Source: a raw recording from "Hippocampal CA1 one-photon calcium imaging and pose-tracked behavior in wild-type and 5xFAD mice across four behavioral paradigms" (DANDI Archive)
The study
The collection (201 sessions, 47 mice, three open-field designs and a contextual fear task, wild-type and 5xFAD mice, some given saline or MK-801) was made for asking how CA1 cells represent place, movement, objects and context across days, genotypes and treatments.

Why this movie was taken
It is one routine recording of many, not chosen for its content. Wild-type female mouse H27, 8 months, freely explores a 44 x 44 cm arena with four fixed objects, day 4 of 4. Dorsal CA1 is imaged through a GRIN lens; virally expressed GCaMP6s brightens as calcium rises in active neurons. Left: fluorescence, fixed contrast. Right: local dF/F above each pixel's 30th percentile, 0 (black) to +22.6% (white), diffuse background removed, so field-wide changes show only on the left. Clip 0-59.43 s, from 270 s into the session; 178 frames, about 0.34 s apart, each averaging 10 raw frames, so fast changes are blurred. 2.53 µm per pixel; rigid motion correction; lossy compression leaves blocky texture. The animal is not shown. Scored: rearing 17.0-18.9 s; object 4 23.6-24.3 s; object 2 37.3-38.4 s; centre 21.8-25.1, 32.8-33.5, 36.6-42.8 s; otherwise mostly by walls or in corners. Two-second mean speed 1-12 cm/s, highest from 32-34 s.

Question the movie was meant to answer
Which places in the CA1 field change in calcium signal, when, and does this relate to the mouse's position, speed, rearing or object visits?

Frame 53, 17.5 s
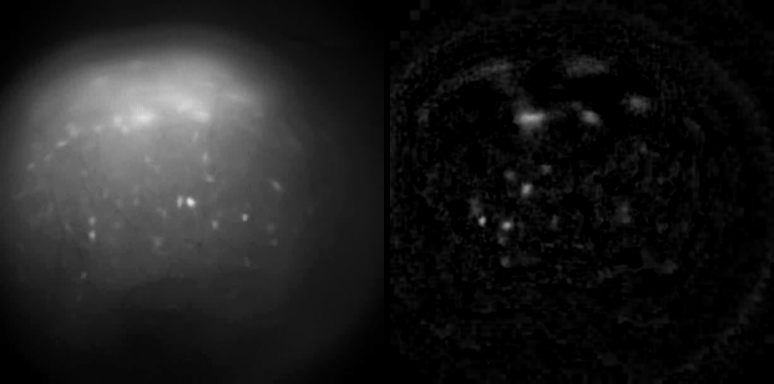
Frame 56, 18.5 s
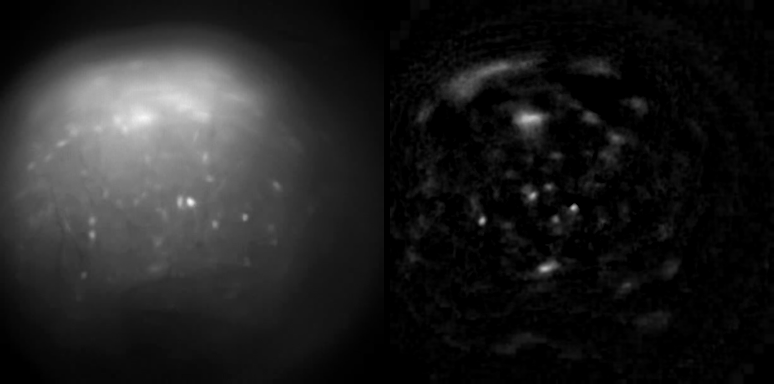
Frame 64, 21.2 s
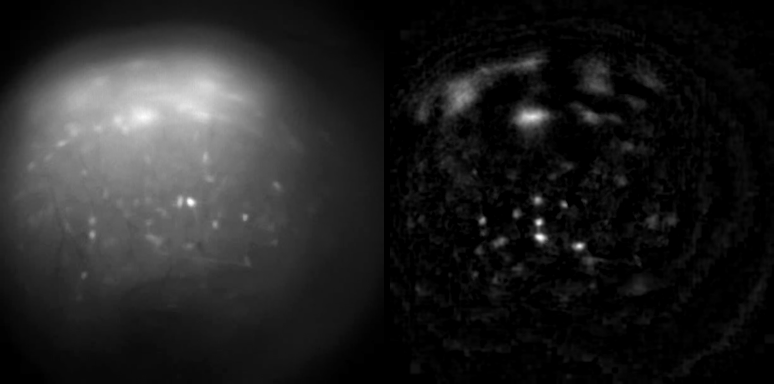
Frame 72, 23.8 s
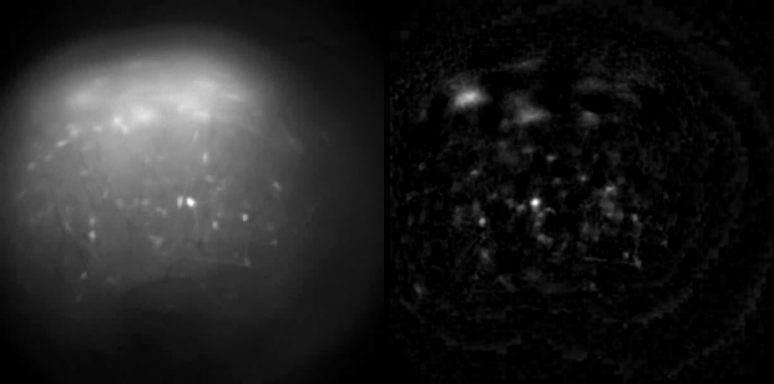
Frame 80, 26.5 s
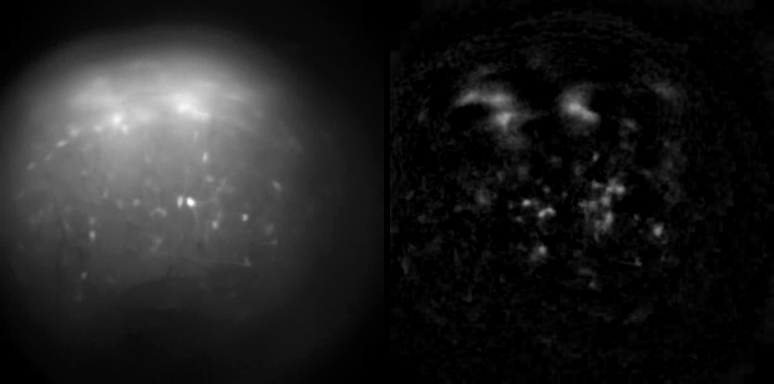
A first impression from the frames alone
Diffuse CA1 fluorescence follows running speed while the compact cells mostly do not. Seen: by the notes' measurements, raw signal rises about 11-13% around the rear and both fast runs, and it sinks again as the mouse slows at the end. Its rank correlation with two-second speed is 0.80, above every time-shifted comparison. Only 8 of 110 bright sites follow speed, about what chance gives. Inference: the pooled signal could be neuropil and out-of-focus calcium set by locomotor or arousal state, while resolved cells code other variables. Blood volume, light path and slow focus change remain real rivals. The correlation is solid for this minute; its cause is open.

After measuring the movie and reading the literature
CA1's background glow tracks running speed
In six one-minute recordings from five mice, the diffuse glow of the imaged hippocampus was brighter when the mouse moved faster, while few small bright spots did so beyond their surroundings; whether calcium or optics causes the glow is untested.

The reader saw that the diffuse CA1 glow follows running speed while compact cells mostly do not. As a measurement this holds. In the main movie the tissue mean tracks two-second speed with a rank correlation of about 0.8, above all 29 shifts, and 0.73 after detrending. Fast bins are 7.5% brighter than slow ones. Parts of the blurred upper band hardly follow, and during the rear itself the signal is low, rising only late.

The relation is positive in 6 of 6 movies from five mice and beats every shift in 5 of 6. Signals matched to another movie's speed average -0.04; the joint shift test gives p = 0.0003. All are wild-type mice, one minute each, so nothing is claimed for the 201 sessions.

Against surrounding rings, 43 of about 716 compact sites followed speed positively and 43 negatively. A speed signal of background size would have been found in 66-97% of sites. But ring subtraction removes whatever a cell shares with its surroundings: few sites exceed the background's response, which is not the same as cells ignoring movement.

The cause is untested: there is no calcium-independent channel, LED record or accelerometer. I favour pooled calcium from neuropil and blurred cells at about 60%. The support is mixed. After removing the common change, regional differences still follow speed beyond every shift in 4 of 6 movies, one marginal, and not in other4 or other6. A slow decay clearly helps in only 2 of 6. Spot contrast rises less than a light change would give in 2 of 6, by a noisy measure; in the other four, including the main movie, a light-level change is not excluded. Most of the tile variance is one proportional change, as a light change would also give. Image motion and focus co-vary with the glow in some movies, but removing either leaves 0.38-0.87. Blood volume has the wrong expected sign; vessels were not measured.

Processing: averaging 7-10 raw frames, fixed linear contrast and resizing cannot themselves create a speed-locked change of 5-19%; the right panel, which removes the background, was not used. Averaging and two-second speeds do blur timing. Any gain change in the raw recording would pass straight through. Choice of excerpt could favour clips with varied speed, and one clip per session cannot show consistency over the session.

The record does not report this and no source paper was found. The nearest opened papers show CA1 cell events rising with locomotion (PMC10641898; PMC4221229). What is left is a modest new case: raw background tracks movement, and routine background removal discards it.

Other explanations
1. LED, coupling or light-path gain varying with movement, about 20%. For: near-proportional change, especially other6 (tile pair r at least 0.94); spot gain compatible with 1 in 4 of 6 movies, including main. Against: residual tile relation in main, other2, other5; slow decay in other3, other6. Untested directly. 
2. Focus, tilt or motion, about 8%. For: high-pass amplitude co-varies with the glow (r 0.57 main, 0.68 other2, 0.69 other5); shifts correlate with it (up to -0.75, other2). Against: partial correlation 0.40-0.80 with motion and shift removed, 0.38-0.87 with a gain-free focus index removed. The index varied by 0.01-0.04 (SD); a 0.7 px blur lowers it by 0.04-0.09 as positive control. It is insensitive to tissue already out of focus. 
3. Blood volume, about 6%. Dilation during movement should darken green fluorescence (established knowledge), the wrong sign; vessel diameter not measured. 
4. Additive or scattered light, about 5%. For: dim zones rise more in percent (10.2 against 6.7%, main); Against: absolute slope 1.7 in the darkest 3% of pixels against 58-148 in tissue, main. 
5. Chance or shared slow drift, about 1%: checks.

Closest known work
Nearest: PMC10641898 (opened), wide-field one-photon CA1 GCaMP6f, head-fixed mice: event rate 1.71 at rest to 2.79 per min running in WT; 25.7% of WT cells movement-modulated. Same: CA1 calcium rises with locomotion. Differs: background-subtracted cells, the ring background being removed. Note that its 25.7% exceeds the about 6% of sites here; one-minute clips and a stricter test may explain this. PMC4221229 (opened), freely moving CA1 miniscope, GCaMP3: 0.63 inactive to 0.82 active events/min per cell, event rate plotted against speed in Fig S2 (caption only). Differs: cell events. PMC11957252 (opened): movement and haemodynamic artefacts correlate with behaviour in photometry and need an isosbestic control; its fibre bending does not apply to a miniscope. PMC12219470 (opened): two-colour CA1 miniscope with static dTomato, the control needed; passages read give no background-speed relation. PMC8775446 and PMC9908073 opened: cells or background-removed tiles only in passages read. PMC9314334: no match for the words sought. Left as new: only the raw-background measurement in this dataset and its contrast with locally subtracted sites.

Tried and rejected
Rearing as driver: inconsistent; residual after speed -2.3% main (1 bout), +0.5% other3 (9), +14.6% other2 (1), +5.1% other5 (1), +18.6% other6 (1). Of 12 rear-triggered rises 11 were positive, but the statistic is a maximum and is positive at random times (median 2.5-4.2%). Slow kernel as general proof of calcium kinetics: withdrawn, clear in only 2 of 6. My first tile count of 122 of 510 pooled movies and ignored dependence between tiles; replaced by per-movie shift nulls. Compact cells as insensitive to running: not shown, since local subtraction removes anything shared with the surround, and pooled subtracted z-scores are weakly positive in all six movies (0.03-0.47; none significant). Detection of an injected background-size signal ranged 66-97% over movies. Checks crashed; rerun as a check.

